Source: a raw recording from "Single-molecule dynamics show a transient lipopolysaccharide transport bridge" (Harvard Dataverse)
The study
The authors label one subunit of the machine (LptA, B, C, D or E) and film single molecules in bacteria, inferred to be live Escherichia coli. These proteins carry LPS from the inner to the outer membrane. Some recordings are fast, for tracking; others, like this one, are slower, for spot lifetimes.

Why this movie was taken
It is one of several recordings of cells carrying an arabinose-inducible LptC-LptA fusion, here the control without arabinose; others are induced. Grey spots are fluorescently labelled LptB, the cytoplasmic ATPase of the inner-membrane complex (subunit inferred from strain numbers; tag and dye unknown). TIRF lights only the cell side next to the coverslip; cell outlines are not shown. Nothing is added during the movie. It shows the first 150 of 400 frames, 0.50 s apart (0 to 74.8 s), in a spot-rich 30.7 µm square, 0.080 µm per pixel after 2x enlargement. Smoothing, static background subtraction and fixed contrast were applied, without bleach or drift correction. Brightness and spot counts cannot be compared between movies. Spots may vanish by bleaching, blinking or leaving the lit zone; some may be dye on the glass.

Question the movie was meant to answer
How long do labelled LptB spots last in cells without fusion induction, for comparison with induced cells?

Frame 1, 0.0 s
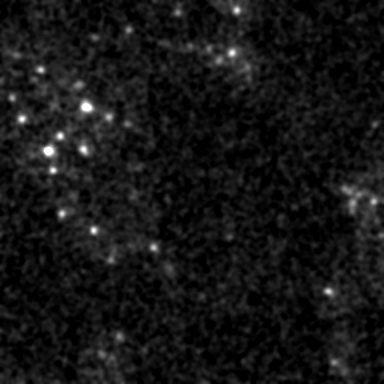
LptB is the ATPase that powers LPS export. From other work, two LptB copies sit beneath LptF and LptG in the inner membrane, and ATP hydrolysis drives LPS out of the bilayer onto LptC, then along periplasmic LptA to LptD-LptE in the outer membrane. When LptA links the two membranes, the inner-membrane complex should be tethered to a nearly immobile outer-membrane partner; without that bridge it should diffuse. Labelled LptB can therefore report from the cytoplasm on bridge assembly and breakup. These cells carry the LptC-LptA fusion gene uninduced, so they should rely mainly on native LptC and LptA, barring leaky expression, and set the reference lifetime.

At the start, roughly two dozen LptB spots are visible, densest in one group, presumably over several cells. Many are compact, as expected for molecules that hardly move during an exposure, but one frame cannot show that they are bridged, or even inside cells. The two brightest could hold both labelled copies of an LptB dimer, or several neighbouring complexes. Fainter, hazy patches elsewhere may be mobile or out-of-focus LptB, or cell autofluorescence. Later frames will show which spots persist, but bleaching will cap any apparent lifetime.

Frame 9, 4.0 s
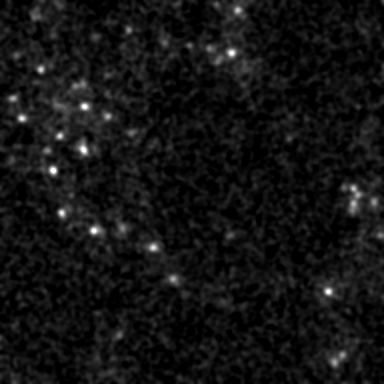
Two kinds of LptB behaviour now separate. Most compact spots, including those strung along the lower edge of the dense group, stay in place for 4 s. A complex free in the inner membrane should wander visibly in that time, so these LptB molecules are probably anchored, as a bridge to the outer membrane would predict, although dye stuck to glass would look the same.

A smaller population is less settled. One hazy spot shifts roughly half a micrometre between two fixed neighbours from 2.0 to 3.5 s, then is lost, consistent with unbridged complexes diffusing. Another spot appears beyond the end of the string at 2.0 s and holds still afterward, perhaps LptB being captured into a bridge.

The two brightest spots lose signal differently: one drops by 0.5 s to ordinary brightness and stays there, while the other fades over several seconds to a faint remnant. Both therefore probably held several labels. Bleaching or departure of a mobile neighbour could explain the losses, so they need not be bridge breakup.

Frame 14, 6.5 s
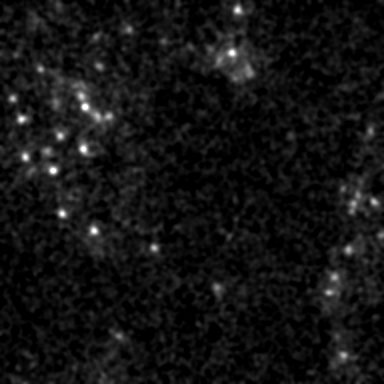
LptB is still arriving at and leaving fixed positions while most anchored molecules hold still. The late arrival beyond the end of the string, suggested earlier as a capture, dims at 5.0 s and is gone by 5.5 s. Its visible stay was therefore about 3 s, with both start and end recorded. Neighbours along the string remain, so focus loss is unlikely, but bleaching, blinking or bridge release would each look like this.

A new LptB spot comes up within the dense group at 5.0 s and stays put through 6.5 s, another candidate for capture from the mobile pool, although a blinking label could mimic it.

That mobile pool is probably visible too. Around one fixed spot, a hazy signal a few micrometres across changes shape from frame to frame, as expected if unbridged complexes smear during each exposure beside an anchored one. At 6.5 s, extra spots appear beside several fixed ones; a single frame cannot show whether they will bind.

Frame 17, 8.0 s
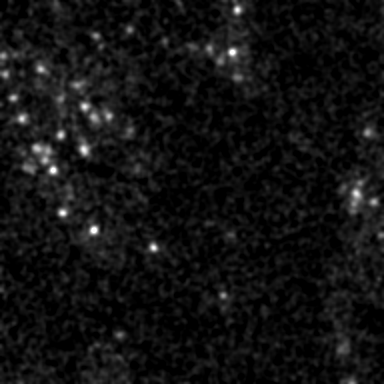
LptB keeps exchanging between fixed and mobile states, most clearly in one cell-sized area of the dense group. An LptB spot that was bright there at 6.5 s dims at 7.0 s and is lost by 7.5 s. Weak signals then shift around its site, and at 8.0 s four hazy spots fill about 2 µm beside a neighbour that never moves. One released complex cannot account for four spots, so several mobile complexes are probably passing through; bleaching could equally explain the loss.

Around the fixed spot with the changing haze, two fainter LptB spots keep their places as the haze passes over them. The compact signals left there at 7.0 to 8.0 s are therefore more likely older anchored complexes uncovered than new captures.

Some stays are brief: two spots beside another cluster appear only at 6.5 s. An LptB next to them that had been fixed since the start also drops out by 7.0 s, ending a visible stay of at least 6.5 s by release or bleaching. All three main string members and most other compact spots stay put through 8.0 s, arguing against general focus loss and fitting stable anchoring, though stuck dye is not excluded.

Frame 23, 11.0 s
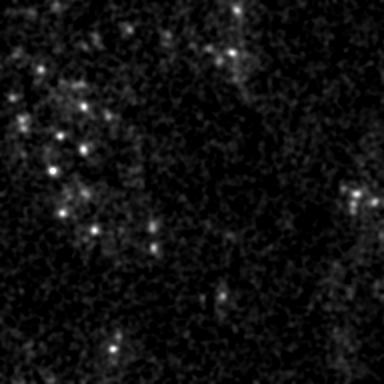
LptB stays mobile in the cell-sized area where four hazy spots gathered. They fade by 8.5 s and are almost gone at 9.0 s, then two spots sharpen there at 10.0 s, weaken at 10.5 s and are lost by 11.0 s. Their return cannot be explained by bleaching alone. Unbridged complexes moving within one cell probably slow or bind only briefly, though blinking would look similar. The neighbour beside them never moves, so local focus loss is unlikely.

At the outer side of the group, a fixed LptB spot elongates at 9.5 s, and from 10.0 s a second spot sits about 0.7 µm away, holding through 11.0 s. This is a possible new capture. Another spot in the group, present at 8.5 s, has vanished by 9.0 s, by release or bleaching.

A new signal beside the string's far end at 11.0 s is too recent to call bound. Beside an isolated fixed spot, another LptB has been visible since 10.0 s, but it shifts about 0.3 µm and its brightness jumps from frame to frame, more like a weakly confined complex than an anchored one. The main string members have now held for 11 s, so fixed stays range from about a second to beyond 10 s.

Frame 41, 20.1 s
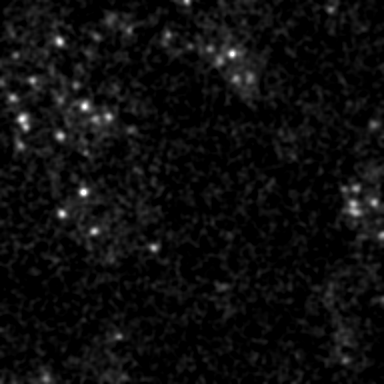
LptB keeps switching between mobile and anchored states. The best capture so far is inside the dense group, between the string members: a hazy LptB patch at 10.5 to 11.5 s gives way to one compact spot by 12.0 s, which then holds still through 20.1 s. An inner-membrane complex docking onto an outer-membrane partner would do this; simple unblinking explains the preceding haze less well.

Losses continue too. The isolated LptB above the upper haze, fixed since the start, is gone by 12.6 s. A bright anchored LptB in the dense group drops out by 14.1 s, leaving a dim fixed signal about 0.3 µm to one side, probably a separate complex. Another, fixed through 18.6 s, is gone by 20.1 s. Neighbours persist, so each ended individually, by bridge release or bleaching.

Neither late arrival stays. The one beside the string's far end is soon lost, and the shifting one beside the isolated lower spot is gone by 12.0 s, while the older fixed spot remains.

Haze still shifts around its fixed LptB, probably unbridged complexes sharing that cell. The three string members and several other LptB spots have held position since the start, giving stays of at least 20 s.

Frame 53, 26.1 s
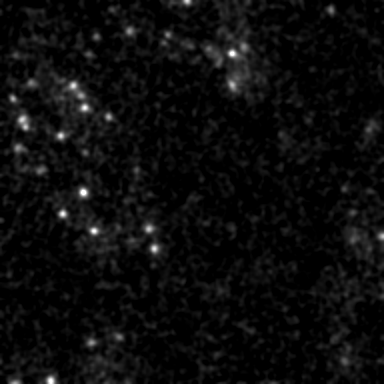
LptB empties from fixed positions in one cell-sized patch while single complexes elsewhere are still settling. About six LptB spots packed within 2 to 3 µm at 20.1 s drop out in steps, to two or three by 23.1 s and to faint traces plus a neighbouring haze by 26.1 s. Two of them had been fixed since the start and end about 2 s apart, near 23.5 and 25.5 s. An LptB spot about 3 µm away holds, so local defocus is less likely. Independent bleaching could explain this, as could bridge breakup returning complexes to the mobile pool; the haze fits the second but does not prove it.

The opposite change occurs low in the field, where an LptB spot appears at 21.6 s and stays put through 26.1 s near an older anchored neighbour, a probable capture of at least 4 s at a place LptB had visited for about 1.5 s from 13.1 s. At the outer side of the dense group, a companion has settled again about 0.7 µm from its fixed neighbour and holds from about 20 s. Around the persistent bright LptB in the upper group, companion spots change position second by second, as unbridged complexes sharing its cell would. Two LptB spots new to the dense group at 26.1 s are too recent to call bound. The main string members still do not move, consistent with long-lived bridges or stuck dye.

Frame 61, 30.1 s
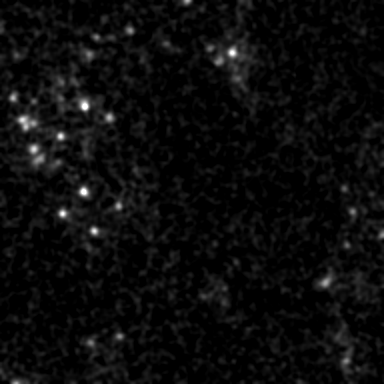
LptB loses its first long-lived string member. The string's far complex, fixed since the start, is still bright at 26.1 s, half as bright at 26.6 s and gone by 27.1 s, ending a visible stay of at least 26 s by bridge release or bleaching. A second LptB, which had come up about 1.7 µm from it only in the last few seconds, fades at the same time, and later spots nearby appear in changed places, as a mobile pool would.

Single complexes also shift and pause within cell-sized patches. At the outer edge of the dense group, a spot bright at 26.6 s is gone by 27.6 s. Another, about 1 µm away, holds through 28.6 s, then gives way to haze at 29.6 s and several spots at 30.1 s. Unbridged complexes that stop only briefly would do this; blinking could not easily make the haze. Inside the dense group, companions beside one fixed LptB appear progressively closer until a single spot remains at 29.6 s, though identities could be exchanged between frames.

The low-field capture has now lasted about 8 s, strengthening that reading. On the opposite side of the field, a haze at 28.6 s condenses by 29.6 s but is still broad, so docking is uncertain. The other two original string members, and the complex that settled between them at about 12 s, remain fixed.

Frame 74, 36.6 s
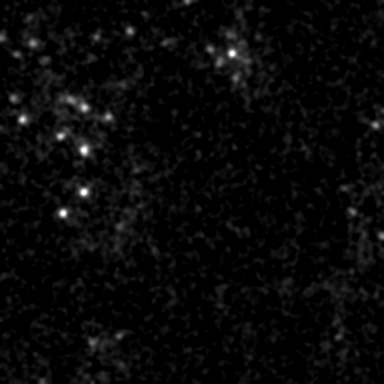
LptB loses a second long-lived string member while other positions fill. That member, still bright at 31.1 s, is gone by 31.6 s, ending a stay of at least 31 s. The remaining original member and the complex that settled at about 12 s do not move, so this was an individual event: bridge release or, equally plausibly after such long exposure, bleaching.

Inside the dense group, LptB returns to a site it left at about 14 s. A compact spot comes up between 32.6 and 33.1 s, within about 0.1 µm of the earlier position, and holds through 36.6 s. Its elongated look comes from the dim fixed neighbour about 0.3 µm away, which has been there since that loss. A lasting outer-membrane partner capturing a new complex would give this return, but so would a label recovering from a long dark state. At the far side of the field, a haze at 31.6 s is followed by a compact LptB at 32.1 s, where a fainter one had been until about 28.6 s; it holds for at least 4.5 s.

In the outer patch, the companion beside the fixed LptB is lost by 31.1 s after about 10.5 s, while other spots there come and go in changed positions, as unbridged complexes would. The broad condensation noted at 29.6 s is gone by about 31 s, so it was probably not stable docking.

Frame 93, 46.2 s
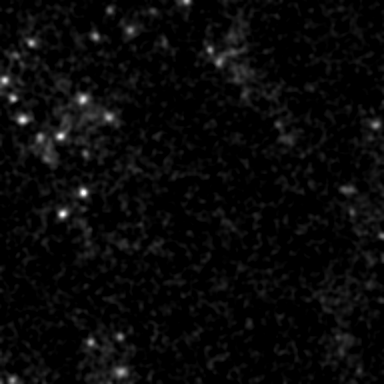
LptB loses three anchored signals while mobile complexes keep circulating. One gives the best sign of release so far. In the group's upper part, an LptB fixed since the start fades at 37.1 s and is gone by 37.6 s, when a bright LptB appears about 1.3 µm away, wanders for about 2 s and is lost by 39.7 s. A complex leaving its bridge and diffusing would look like this, though a passing neighbour coinciding with bleaching is possible. The LptB that had returned to its site at 33.1 s ends by 40.7 s, after about 7 s, leaving the same dim neighbour as before. The bright LptB that persisted in the upper group is fixed at 41.7 s and gone by 42.2 s. Haze and fainter LptB spots remain around it, so that cell is still in focus; release would fit, but bleaching after more than 40 s of illumination is just as plausible.

Extra spots visit within about 1.5 µm of the dense-group losses without staying. The best new capture lies beyond the upper outer side of the group, where an LptB comes up at 36.1 s, is compact by 37 s and still fixed at 46.2 s. Another, at the group's outer edge, flickers at 42.7 s and is steady only from 44.7 s. The low-field pair has persisted, making that capture about 24 s old. The last original string member and the complex that settled at about 12 s still do not move.

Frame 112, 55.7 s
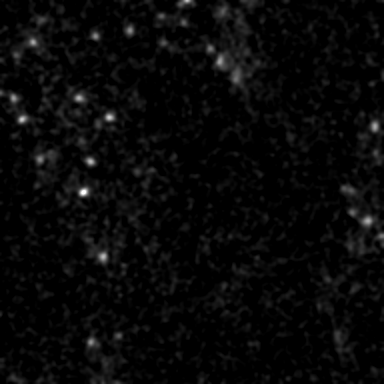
LptB loses its last original string member. It is at full brightness at 48.7 s, half as bright in the single frame at 49.2 s, and gone by 49.7 s. One intermediate frame fits a loss part-way through an exposure and does not show two labels lost in turn. After about 50 s of light, bleaching is at least as likely as bridge release. The neighbour about 2.4 µm away, the complex that settled at about 12 s, does not move.

A second long stay ends in the dense group. An LptB fixed since the start is still bright at 53.2 s and gone by 53.7 s. At 54.2 s a spot appears about 1 µm away, and it too has left by 54.7 s. Release followed by diffusion would fit, as would an unrelated mobile complex. The arrival at the group's outer edge leaves by 50.2 s, after about 5 s.

The clearest isolated stay comes from a faint LptB signal in the otherwise empty lower field, which builds up from 46.7 s, holds fixed through 55.2 s and is gone by 55.7 s. It lasted about 8 s, but in the absence of surrounding haze it could be dye landing on glass. The low-field pair persists, taking that capture to about 34 s.

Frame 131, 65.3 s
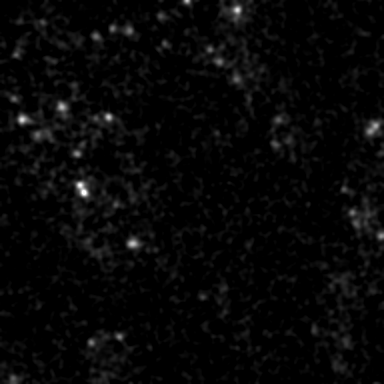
LptB in the dense group moves in and pauses beside complexes that stay anchored. The brightest fixed LptB, the one that settled at about 12 s, holds throughout, but from 62.2 s it gains a companion. The companion starts about 0.9 µm away, blurs to haze at 63.3 to 63.8 s and is compact about 0.65 µm away from 64.3 to 65.3 s, as expected for an unbridged complex slowing nearby. Three frames cannot yet show docking. At the far side, the LptB that has been in place since about 32 s likewise elongates by 63.8 s and is resolved into two by 64.8 s, probably as a mobile complex arrives beside it.

Below the dense group, an LptB fades by 58.7 s. A smeared signal near its site at 60.2 s is followed by one about 2 µm away, which sharpens at 63.8 s, then dims and shifts slightly. This fits incomplete confinement better than firm anchoring, although different complexes could be involved. Beyond the group's upper outer side, the capture of 36 s is lost by 56.7 s, a stay of about 20 s with both ends seen.

Above the upper haze, a bright LptB comes up at 61.7 s and stays put through 65.3 s, within about 0.1 µm of the place where another was lost 49 s earlier. Recapture at a lasting outer-membrane site would do this, but so would a label recovering from a very long dark state. The low-field pair persists, taking that earlier capture to about 43 s.

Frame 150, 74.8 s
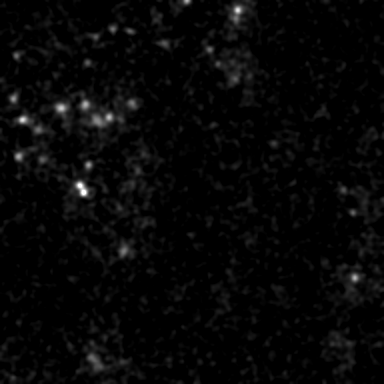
LptB now gives the clearest approach and docking of the movie. The companion beside the brightest fixed complex stays about 0.65 µm away from 65.3 to 74.8 s, so it has probably been captured. Its neighbour, which settled at about 12 s, has held for more than 62 s. Another LptB just above the pair is displaced by about 1.2 µm between 65.3 and 66.8 s, then holds to the end, as if one complex diffused and anchored, though two could be involved. The bright LptB that reappeared above the upper haze also holds, for 13 s so far.

Other positions empty. At the far side, the two resolved LptB spots blur and fade between 65.8 and 67.3 s. One was a brief visitor, but the other had been fixed since about 32 s, so a stay of about 33 s ends there by release or bleaching. In the dense group, a signal vanishes from its site and one returns there by 74.8 s, by rebinding or blinking.

The low-field pair finally ends. The older member, present since the start, is gone by 72.8 s after at least 72 s, and the captured one by 74.3 s, after about 52 s. Separate losses suggest individual release or bleaching. At least three bright dense-group positions were occupied in every frame. Uninduced stays thus span about a second to over 70 s, but bleaching and the movie's end truncate the longest.

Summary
LptB hydrolyses ATP beneath LptF and LptG to push LPS up through LptC and along LptA to LptD in the outer membrane (PMC9972910). Outer-membrane proteins are nearly immobile in E. coli (PMC11912417), so a complete bridge should anchor the complex, while an unbridged complex should diffuse. The movie fits a mixed population. Many LptB spots stayed fixed from the start, while haze and short-lived spots shifted nearby, especially at 6.5–11 s and 22–30 s. Probable captures followed: haze became a compact spot by 12.0 s that still held at 74.8 s, another settled in the low field at 21.6 s, and a companion anchored from 64.3 s. Anchored spots disappeared one by one: the three original string members by 27.1, 31.6 and 49.7 s, and a bright upper spot by 42.2 s. The best candidate for release rather than bleaching is an LptB fixed for 37 s that vanished as a bright, wandering spot appeared about 1.3 µm away.

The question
Partly. Without induction, visible LptB stays run from about a second to over 70 s. Stays with both ends seen include about 3 s (2.0 to 5.5 s), 8 s (46.7 to 55.2 s), 10 s (19.6 to 30.1 s), 20 s (36.1 to 56.2 s), 33 s (from 32.1 s) and 52 s (21.6 to 73.8 s). A simple count of complete fixed stays of about 1.5 s or longer gives a median of 2.5 s, with about a quarter beyond 5 s and about 5% beyond 20 s. Others are cut off: at least three bright dense-group positions are occupied in every frame, and could be long bridges or stuck dye. Total signal falls by about two-thirds during the movie, so bleaching probably ends many stays. The same count gives medians of 2.5–3.0 s in three uninduced recordings and 3.0–4.0 s in three induced ones. This small difference is not evidence of a fusion effect, since bleaching is uncorrected, contrast differs and cells are not outlined; no true bridge lifetime follows.

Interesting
1. LptB returns to the same sites. One above the upper haze is occupied to 12.0 s, empty for 49 s, then occupied again from 61.7 s within about 0.1 µm. A dense-group site refills in the same way after 19 s, and the low-field and outer-group sites were each visited briefly before a longer stay. LptD forms clusters in the outer membrane (PMC11912417), so a lasting site could recapture complexes, but a label recovering from a dark state would look the same. Confidence is moderate for the returns, low for recapture; two-colour LptB/LptD imaging and a blinking control in fixed cells would test it.

2. Mobility seems patchy. The upper haze keeps shifting while spots elsewhere stay fixed. Cells may differ in free LptB, available partners or leaky fusion expression; focus could also differ. Confidence is moderate for the pattern, low for the cause. Cell outlines, tracking per cell and LptA or LptD depletion would test it.

3. Pauses span brief and long stays, perhaps reflecting incomplete and complete bridges. Confidence is low, since passing complexes, stuck dye and bleaching could also give a broad spread. Lifetimes at several laser powers and frame intervals, plus bridge-defective LptA or LptC mutants, would separate these.

